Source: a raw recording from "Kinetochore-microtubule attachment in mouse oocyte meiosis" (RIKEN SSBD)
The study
The authors ask how the stability of kinetochore-microtubule attachments is regulated in space and time during meiosis I in mouse oocytes, considering Aurora B/C kinase, Cdk1, BubR1 and PP2A phosphatase.

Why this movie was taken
It is one of several raw recordings of oocytes expressing a PP2A regulatory subunit, either B56 or PR72, fused to three mEGFPs, probably to compare where the subunits are found. Here it is B56 (by the folder name; isoform not given). No drug or other treatment is stated. Left panel: confocal fluorescence, maximum projection of 17 planes 1.5 µm apart; green is the B56 fusion, magenta is H2B-mCherry (chromosomes). Right panel: transmitted light, middle plane only. There are 66 frames about 15 min apart, 0 to 976 min; the stage at the first frame is not recorded. Field 30 µm, 0.068 µm per pixel. Images are smoothed, gamma 0.8, with one fixed contrast per channel, so a weak signal may be mostly background; bleaching is uncorrected. Projection loses depth, and whole-field jumps are probably re-centring.

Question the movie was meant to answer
Where is the B56 fusion relative to the chromosomes, and does its distribution change over time?

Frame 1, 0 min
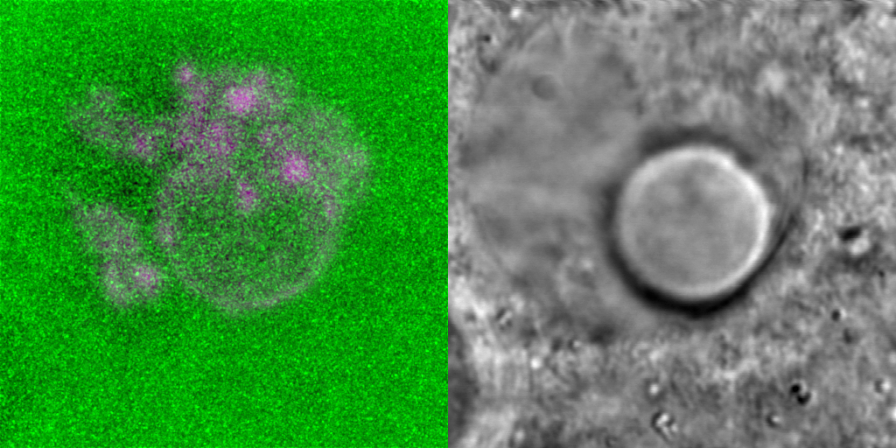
This is a fully grown mouse oocyte still held in prophase I, with its large nucleus, the germinal vesicle, intact. In transmitted light the nuclear outline encloses a smooth, granule-poor nucleoplasm and one prominent round nucleolus. The H2B-mCherry chromatin is decondensed, lying in diffuse patches with a few denser clumps, probably chromocentres of clustered pericentromeric heterochromatin. A thin, partial chromatin shell follows the nucleolar surface, so the oocyte may be near the surrounded-nucleolus configuration, but the projection cannot settle this.

The B56 fusion fills the cytoplasm and is much weaker in the nucleus, with no focus on the chromatin. The 3×mEGFP tag makes it large, and the nuclear envelope probably keeps most of it out. Some signal over the nucleus may be cytoplasm above or below it, or background.

When Cdk1 activates, the envelope should break down, the bivalents condense, and a spindle assemble without centrosomes over several hours. In other work, B56 brings PP2A to kinetochores by binding BubR1, where it opposes Aurora B/C phosphorylation and so stabilises microtubule attachments. The movie therefore asks whether B56, once it can reach the chromosomes, gathers at their kinetochores, and when.

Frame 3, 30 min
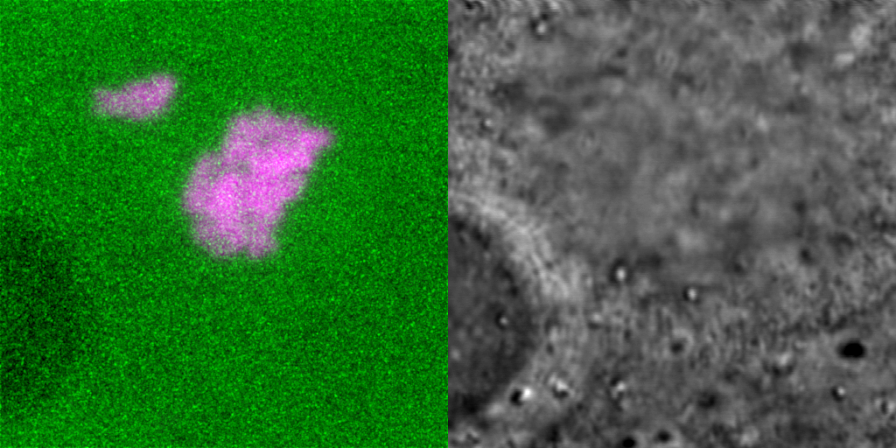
The oocyte has resumed meiosis: Cdk1 has probably become active, and germinal vesicle breakdown occurs within the first 15 minutes. By then the nuclear outline and nucleolus are gone, except perhaps a small faint remnant, and granular cytoplasm is beginning to invade the former nucleus. The chromatin, once spread across the nucleus, has condensed and gathered into one bright H2B mass about 9 µm across, plus a small group a few micrometres away. By 30 minutes the mass is denser and more angular, but individual bivalents are unresolved and the outlying group has not joined. In other work, actin and early microtubules help collect the chromosomes.

With the envelope barrier gone, the B56 fusion fills the former nuclear space, supporting the earlier exclusion reading. It shows no convincing kinetochore foci. Its general dimming may be bleaching, since dilution into the nuclear volume should be slight. A large round body beside the chromosomes is B56-poor, possibly a vacuole or oil droplet.

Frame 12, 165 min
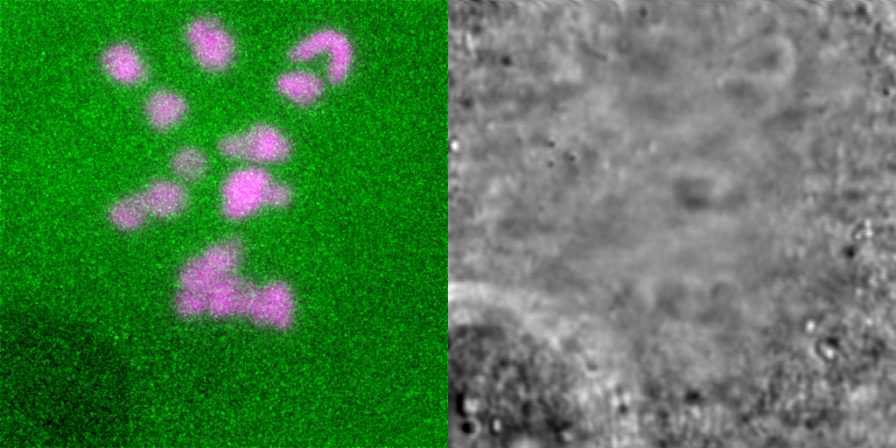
The oocyte has entered prometaphase I: its condensed chromatin resolves into separate chromosome bodies, probably individual bivalents, which then spread through the cytoplasm. The H2B mass is already breaking into distinct short bodies at 60 minutes and is largely resolved by 90. The outlying group also splits, into two bodies, and the spread later extends alongside them. By 165 minutes the chromosomes span about 20 µm, with one drawn into a curved shape and several still overlapping in projection. They are not aligned.

A smooth, granule-poor zone surrounds them, probably where microtubules are assembling and excluding organelles, though microtubules are unlabelled. In other work, microtubules growing around the chromosomes push bivalents outward before a bipolar spindle gathers them into a belt, which fits this dispersal.

The B56 fusion forms no convincing paired foci on the bivalents, though weak kinetochore binding could be hidden. Its diffuse pool is no longer even: it becomes broadly brighter in the granule-poor zone, by roughly 15% at 90 minutes and 20–25% at 150, so B56 may associate with the assembling spindle or simply fill space that organelles have left. Its overall brightness rises and falls between time points, so the earlier dimming is not clear evidence of bleaching.

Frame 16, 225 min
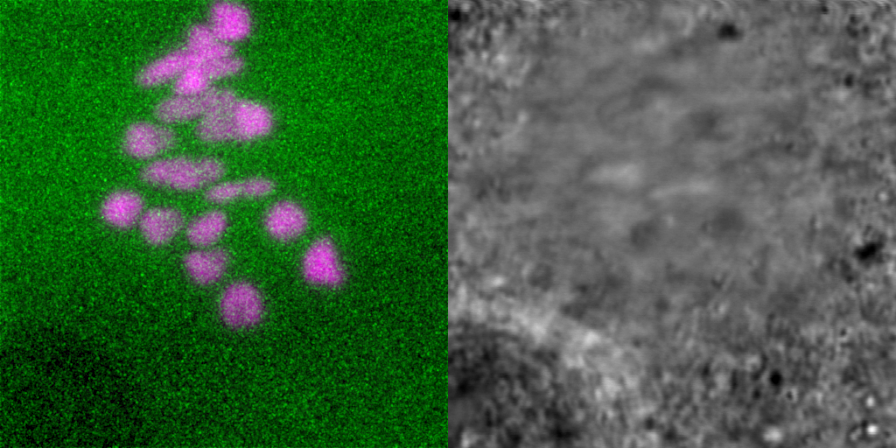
The oocyte is probably organising its microtubules into a bipolar array, and some bivalents are coming under tension along a shared axis. Between 165 and 195 minutes the chromosomes mostly shuffle. By 210 minutes they form a column about 11 µm wide and 22 µm long, and several are tilted the same way. At 225 minutes two central bodies are stretched to roughly 4–5 µm, nearly parallel and crosswise to the column; the thinner one has two lobes, as expected if its homologues were pulled toward opposite poles. The granule-poor zone develops faint streaks along a similar direction, which supports spindle fibres, though microtubules are unlabelled.

Alignment is incomplete: rounder bodies spread out again at one end of the column, bringing its width to about 16 µm. These may be unstretched or seen end-on.

The B56 fusion shows no paired foci, even at the tips of the stretched bivalents, so any kinetochore pool is too weak to stand out here; absence is not shown. Its diffuse pool follows the granule-poor zone, roughly 30% brighter inside than just outside, a broad gradient around the chromosomes rather than a signal on them.

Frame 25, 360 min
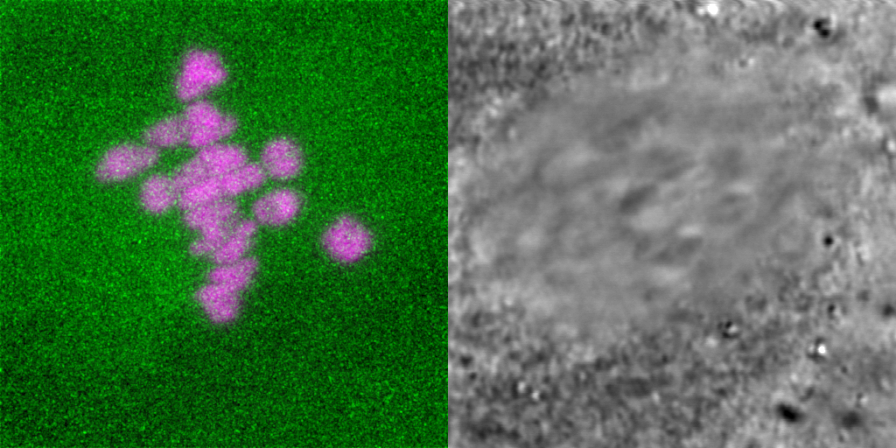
The oocyte is drawing its bivalents toward a spindle equator, but the band does not tighten steadily. From 240 to 300 minutes it shortens from about 21 to 19 µm while more bivalents stretch, and by 300–330 minutes several lie parallel at 4–6 µm long. Their shared tilt changes along with the streaks in the granule-poor zone, supporting the earlier reading that spindle fibres pull homologues toward opposite poles. By 360 minutes that zone is an oval about 23 × 17 µm, probably the spindle's outline.

The band is narrowest at 315 minutes, when the central 80% of the chromatin spans only about 6 µm across it, but it reopens to over 8 µm by 330. At 360 minutes overlapping bivalents again form a narrow central column, with several well off it; one rounded body lies about 8 µm toward one pole. It may lack balanced attachment, or be stretched along the viewing axis. In other work, Aurora B/C destabilises faulty attachments so that such bivalents can reattach.

The B56 fusion forms no consistent paired foci. It stays roughly 25–40% brighter in the spindle zone than in the granular cytoplasm beside it. Its overall brightness drops and recovers repeatedly, so this is not steady loss.

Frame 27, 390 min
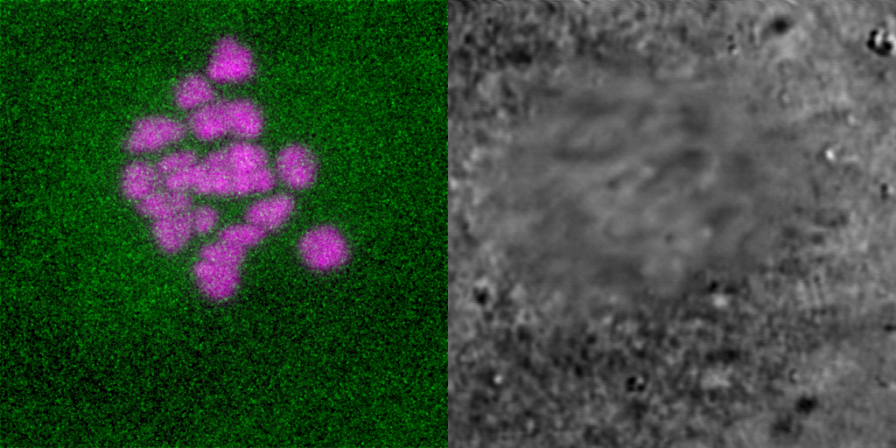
The oocyte still lacks a stable metaphase plate. The narrow central column of 360 minutes opens into separate bodies by 375, and at 390 the bivalents occupy a loose band about 13 µm wide and 18 µm long. The group's overall extent hardly changes, because bodies already lay off the column; what changes is how the central bivalents overlap. Several bivalents remain stretched with a similar tilt, and the granule-poor zone keeps its streaks, so the spindle itself has probably not collapsed.

Either bivalents are still moving along the spindle as attachments are lost and remade, or the spindle has tilted and exposed chromosomes that overlapped before. In other work, oocyte bivalents go through repeated attachment correction before they biorient stably. The rounded outlier stays unaligned, 4–5 µm from its nearest neighbour.

The B56 fusion is dimmer overall, within its earlier fluctuations, but remains brighter in the spindle zone than outside it and shows no paired kinetochore foci.

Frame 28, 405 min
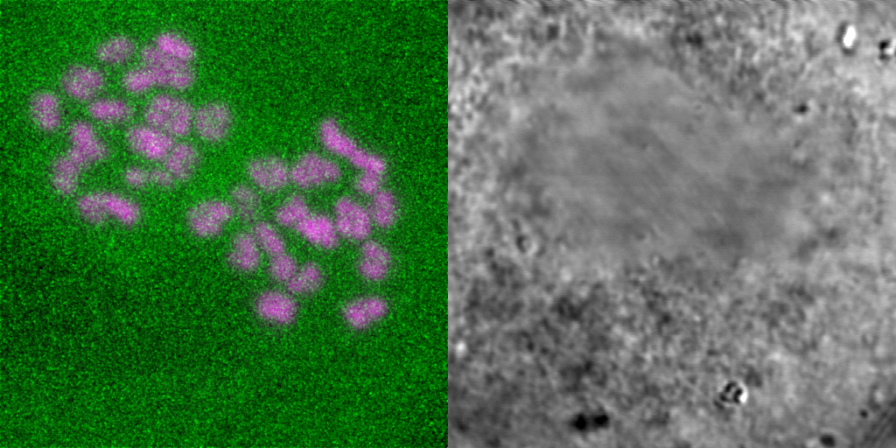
The oocyte has entered anaphase I: within 15 minutes its homologous chromosomes have come apart and moved toward opposite poles. Two sets now lie about 14 µm apart, centre to centre. Their bodies are more numerous and mostly smaller and fainter in H2B, as expected of homologues rather than intact bivalents. In other work, APC/C destroys securin and cyclin B, freeing separase to cut arm cohesin, while Sgo2-bound PP2A-B56 protects centromeric cohesin, keeping sister chromatids paired [PMC7072534].

Both sets are loose, with a few bodies trailing inward. The rounded outlier was still unaligned at 390 minutes, so anaphase probably began without full alignment; its fate cannot be traced.

The separation axis and faint spindle streaks lie at a wide angle to the earlier bivalent tilt, so the spindle probably rotated, or that tilt was a poor guide to its axis.

The B56 fusion is brighter throughout the field, most of all around one set and between the two. Because the surrounding cytoplasm brightens even more, its excess in the spindle zone falls to roughly 15%, so this is not clear recruitment. It shows no centromere foci.

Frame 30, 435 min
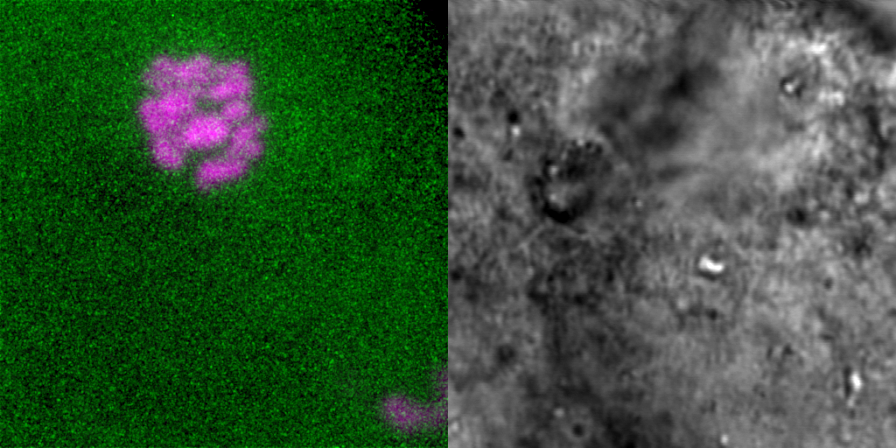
The oocyte is completing chromosome segregation, and the tracked homologue set is drawing together near one spindle pole. At 420 minutes this set is still loose, and one chromosome lags about 3 µm behind it, toward the other set, which is barely inside the field. By 435 minutes the followed set is a compact cluster about 9 µm across with no separate laggard; the late chromosome has probably joined it, though overlap could hide it. The visible parts of the two sets are now at least 20 µm apart.

The cell surface enters view, so the spindle lies near the cortex, and the first polar body is probably being extruded. No complete cleavage furrow is visible, and which set the egg keeps cannot be told.

The B56 fusion shows its first distinct structure: a streak about 4 µm long between the sets at 420 minutes, gone by 435. It may be midzone or midbody, where B56 has been reported in somatic cells, or cortex seen edge-on. No centromere foci appear.

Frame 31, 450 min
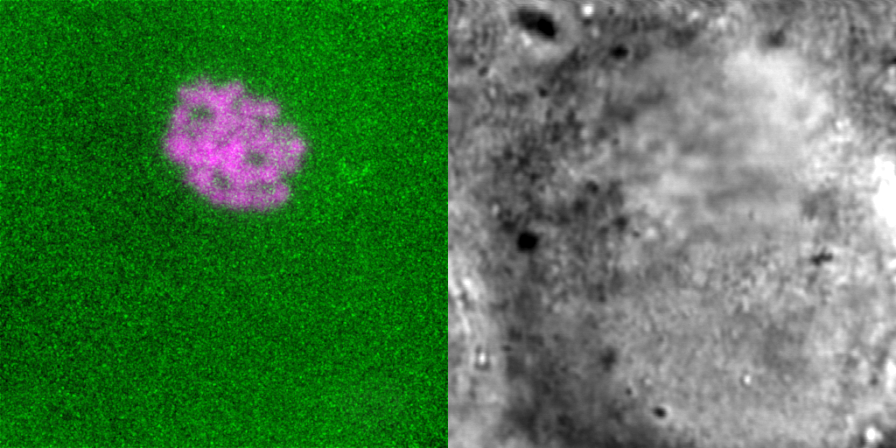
The oocyte is finishing the first division: the homologues in the tracked set are packing into one mass, as expected around telophase I. At 435 minutes the cluster still showed separate bodies with clefts between them. Now their H2B signal is nearly continuous, broken by a few roughly 1 µm gaps, while the mass stays about 9 µm across. The chromosomes have therefore closed up against each other rather than moved much closer to the pole, although a tilt of the set could also hide the clefts. In other work, mouse oocytes pass from meiosis I to II without rebuilding a nucleus, and no envelope is evident here.

The B56 fusion forms a faint, irregular patch about 8 µm from the cluster, beside a smooth, weakly streaked zone that is probably remaining spindle. This may be the midzone or midbody material suspected at 420 minutes, but the partner set has left the field, so that is a guess. The chromosomes still show no B56 foci.

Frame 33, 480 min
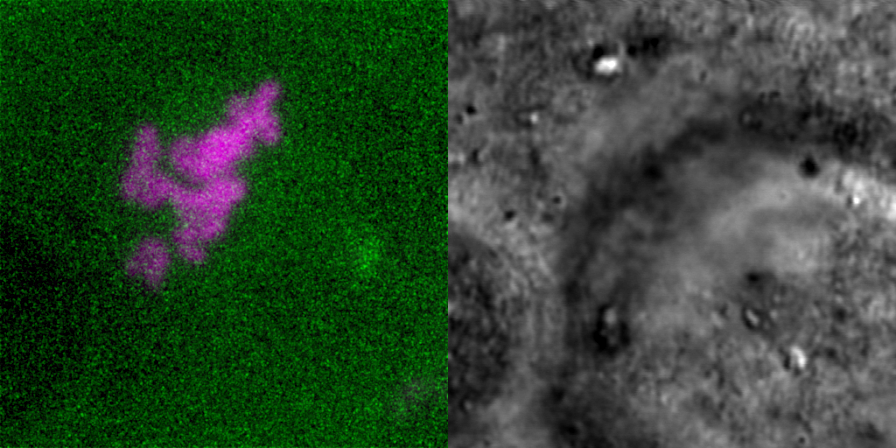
The oocyte is probably passing directly into meiosis II: the tracked set, tightly packed at 450 minutes, is reopening while its chromosomes stay condensed. By 465 minutes it has lengthened to about 11 × 7 µm. By 480 it extends about 16 µm, with deep clefts, side branches and one nearly detached body. Renewed microtubule forces on sister-chromatid pairs, as Cdk1 activity rises again, could cause this; a change in the set's tilt may add to it. The tight packing was therefore brief, and no rebuilt nucleus is evident.

At 480 minutes a broad curved boundary sweeps past the set, probably the rim of the rounded first polar body lying partly above or below the egg. Just inside it in projection, the B56 fusion forms a compact patch, about 2–3 µm across and 11 µm from the set, after being hard to discern at 465 minutes. A place between egg and polar body would fit midzone or midbody material, though its link to the 450-minute patch is uncertain. A small H2B body about 18 µm away at 465 minutes could belong to the partner set or be a stray chromosome. The chromosomes still lack B56 foci.

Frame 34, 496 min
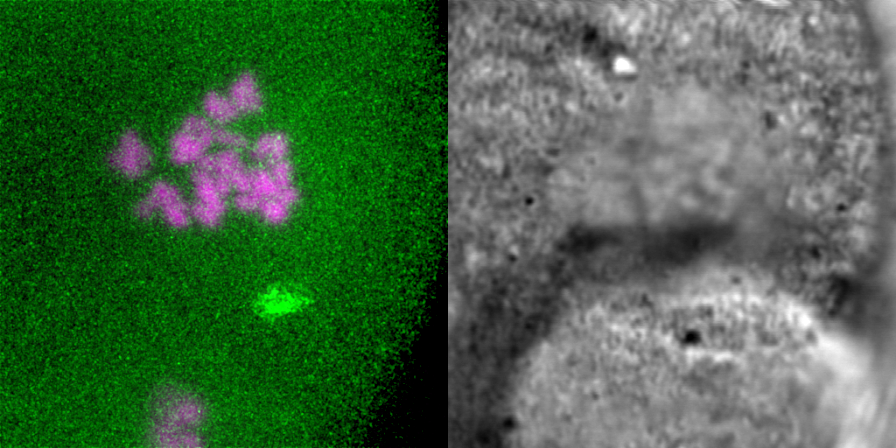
The oocyte is probably in late cytokinesis of meiosis I, with the B56 fusion concentrated at the midbody joining egg and first polar body. A rounded cell body with a curved boundary now shows beside the tracked homologues, with a notch where its surface meets the main cell's. The partner H2B set reappears inside this body, about 17 µm from the tracked set, which suggests that the tracked set is the one the egg keeps.

The B56 fusion forms an intense body, about 4 × 2 µm, at this boundary and roughly equidistant from both sets. This strengthens the midbody reading. It brightens far more than the cytoplasm around it, so B56 is probably accumulating or compacting there, though a shift in focal depth could contribute. PP2A there might act on Aurora B/C or other midbody substrates.

The egg's set opens further into separate bodies within a granule-poor zone, fitting sister-chromatid pairs entering prometaphase II. They show no B56 foci.

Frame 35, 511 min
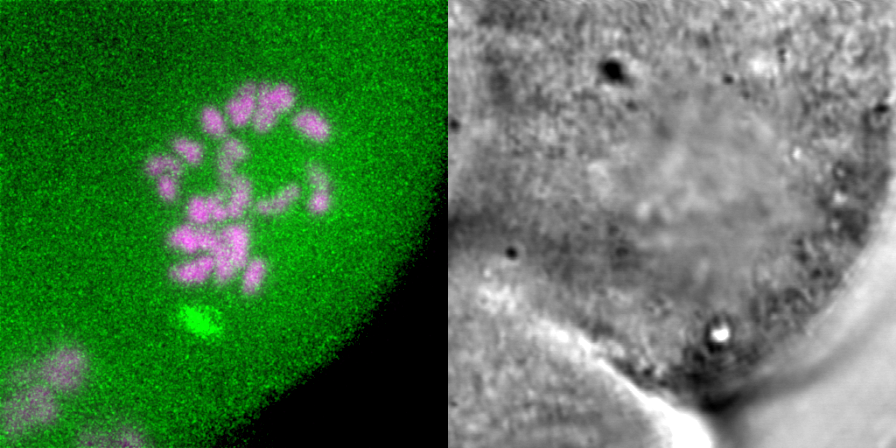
The egg's chromosomes are dispersing further, which strengthens the reading of prometaphase II. The set that was clustered at 496 minutes has resolved into perhaps 15–20 short, condensed bodies about 2 µm long, near the 20 sister-chromatid pairs expected. Several form an open arc around a nearly chromosome-free space, while others still overlap at the end facing the polar body. The set has lengthened from about 10 to 14 µm along one direction. Growing microtubules are probably pushing the pairs outward within the granule-poor zone, as suggested in prometaphase I, though a changed viewing angle could help open the arc.

The B56 fusion keeps its intense body, now about 3 × 2 µm and roughly midway between the two sets, so the probable midbody persists. It projects slightly to the egg side of the cell boundary, which may reflect a different depth. Diffuse B56 looks somewhat brighter around the egg's chromosomes, but no kinetochore foci stand out. The partner set also shows separate groups.

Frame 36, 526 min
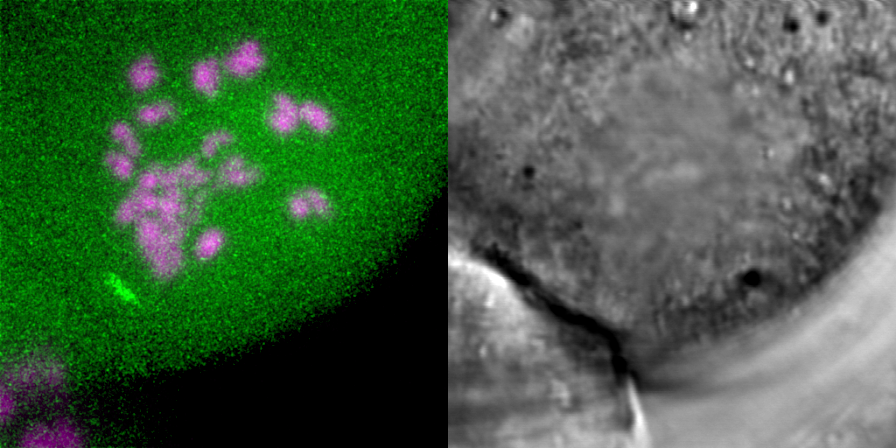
The egg's sister-chromatid pairs are still dispersing, as expected in early prometaphase II. Since 511 minutes the set has widened from about 12 to 15 µm and lengthened from about 14 to 16 µm. Individual bodies now stand well apart on the side away from the polar body, while those nearest it remain a crowded group. One outlying body has two lobes, possibly the two sister chromatids. Spreading in both directions favours microtubules pushing the pairs outward over a tilt alone, and the granule-poor zone still surrounds most of them.

The B56 fusion's probable midbody has become a thin rod, about 3 µm long and 1 µm wide, lying parallel to the egg–polar body boundary and just on the egg side. It may be compacting or losing B56 as cytokinesis matures, or be a flattened plate now seen edge-on; the boundary's reversed contrast indicates a focus change. The chromosomes still show no B56 foci.

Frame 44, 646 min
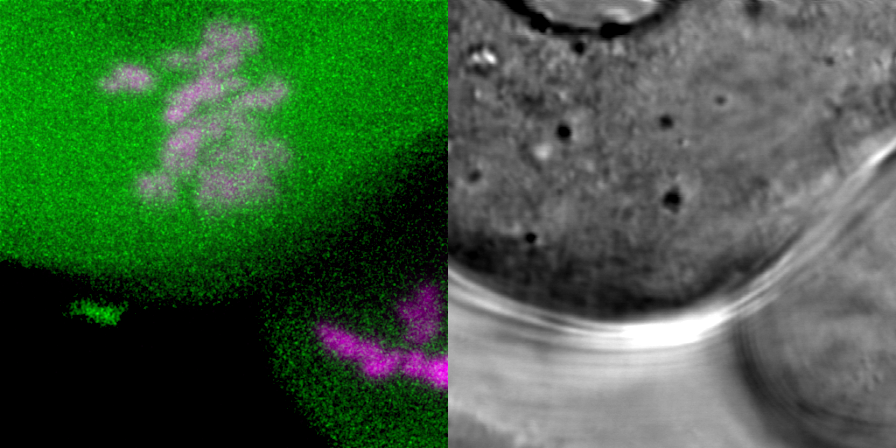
The egg has gathered its sister-chromatid pairs from the scattered prometaphase II array into a band, probably on a forming metaphase II spindle. At 541 minutes they are still spread in an open ring; by 571 they form a column about 15 µm long. Faint streaks run across it, roughly parallel to the egg surface, as expected of a spindle lying along the cortex. The band then shortens slightly but never becomes a clean plate: at 646 minutes it is still loose, with one body off to the side. Some pairs may lack stable attachments, or the plate is tilted.

The B56 structure overlaps the egg's edge at 541–556 minutes and lies just outside it by 586, while the polar body shifts away, so it is probably a midbody remnant, perhaps after abscission. It is faint at 541, strong again at 601, absent at 631 and visible at 646, so focus or position governs its brightness and steady loss is unsupported. Once the polar body's chromosomes clear the egg's edge at 541 minutes, its diffuse B56 is only about a quarter to a half of the egg's despite bright H2B; a thinner depth of cytoplasm may contribute. The egg's chromosomes show no B56 foci.

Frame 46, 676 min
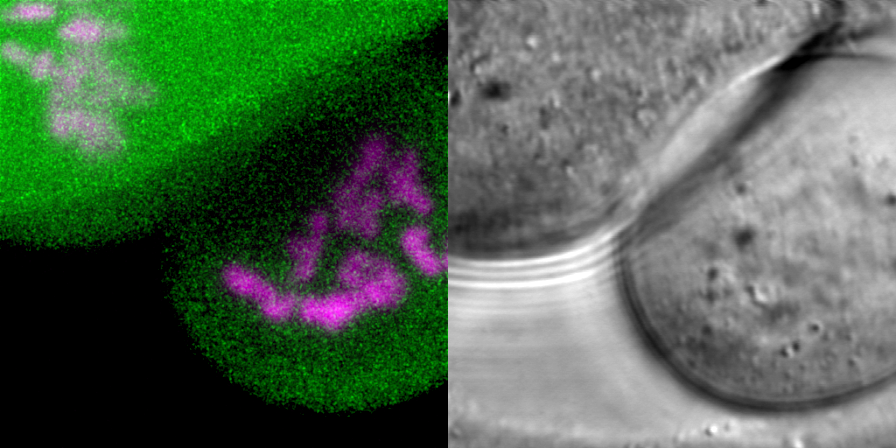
The egg still has not aligned its chromosomes into a clean metaphase II plate. Its sister-chromatid pairs form a loose band at 661 minutes, with several bodies off to the side away from the polar body. Those outliers persist at 676, though the field now cuts off part of the set, so further progress cannot be judged.

The polar body is now mostly in view, at least 19 µm across. Its chromosomes remain condensed, as rods and a joined arc spread over about 15 µm, with no evident nucleus. The arc keeps its shape throughout, unlike the egg's rearranging set, so it is probably not under active spindle organisation. Diffuse B56 is sparse there, weakest on the side facing the egg; depth may contribute.

A lens-shaped clear gap shows between the two surfaces, which supports separation, although focus has shifted. The probable midbody remnant is fainter at 661 minutes, then leaves the field, so its fate is unknown. Neither chromosome set shows B56 foci.

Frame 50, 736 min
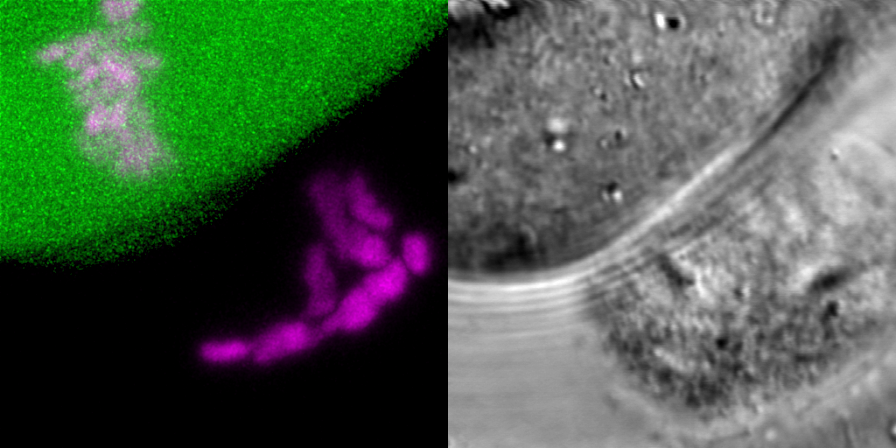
The first polar body has lost its soluble contents, most probably because its plasma membrane ruptured between 721 and 736 minutes. Until 721 it keeps a sparse but definite diffuse B56 signal inside a smooth, rounded outline. By 736 that signal is gone, the outline is ragged, and the cytoplasm has become coarse and clumped. A focus shift cannot explain this, since the H2B chromosomes in the same cell stay bright: nucleosome-bound histone remains while freely diffusing B56 escapes. Mouse first polar bodies commonly degenerate, but light damage could contribute.

The egg keeps its B56, so the two cytoplasms were already separate, which supports completed abscission.

Between 691 and 721 minutes, before rupture, the polar body's chromosome arc slowly opens into a longer chain, though cell rotation could account for this.

The egg's chromosomes still form a loose, uneven band, partly outside the field, without B56 foci.

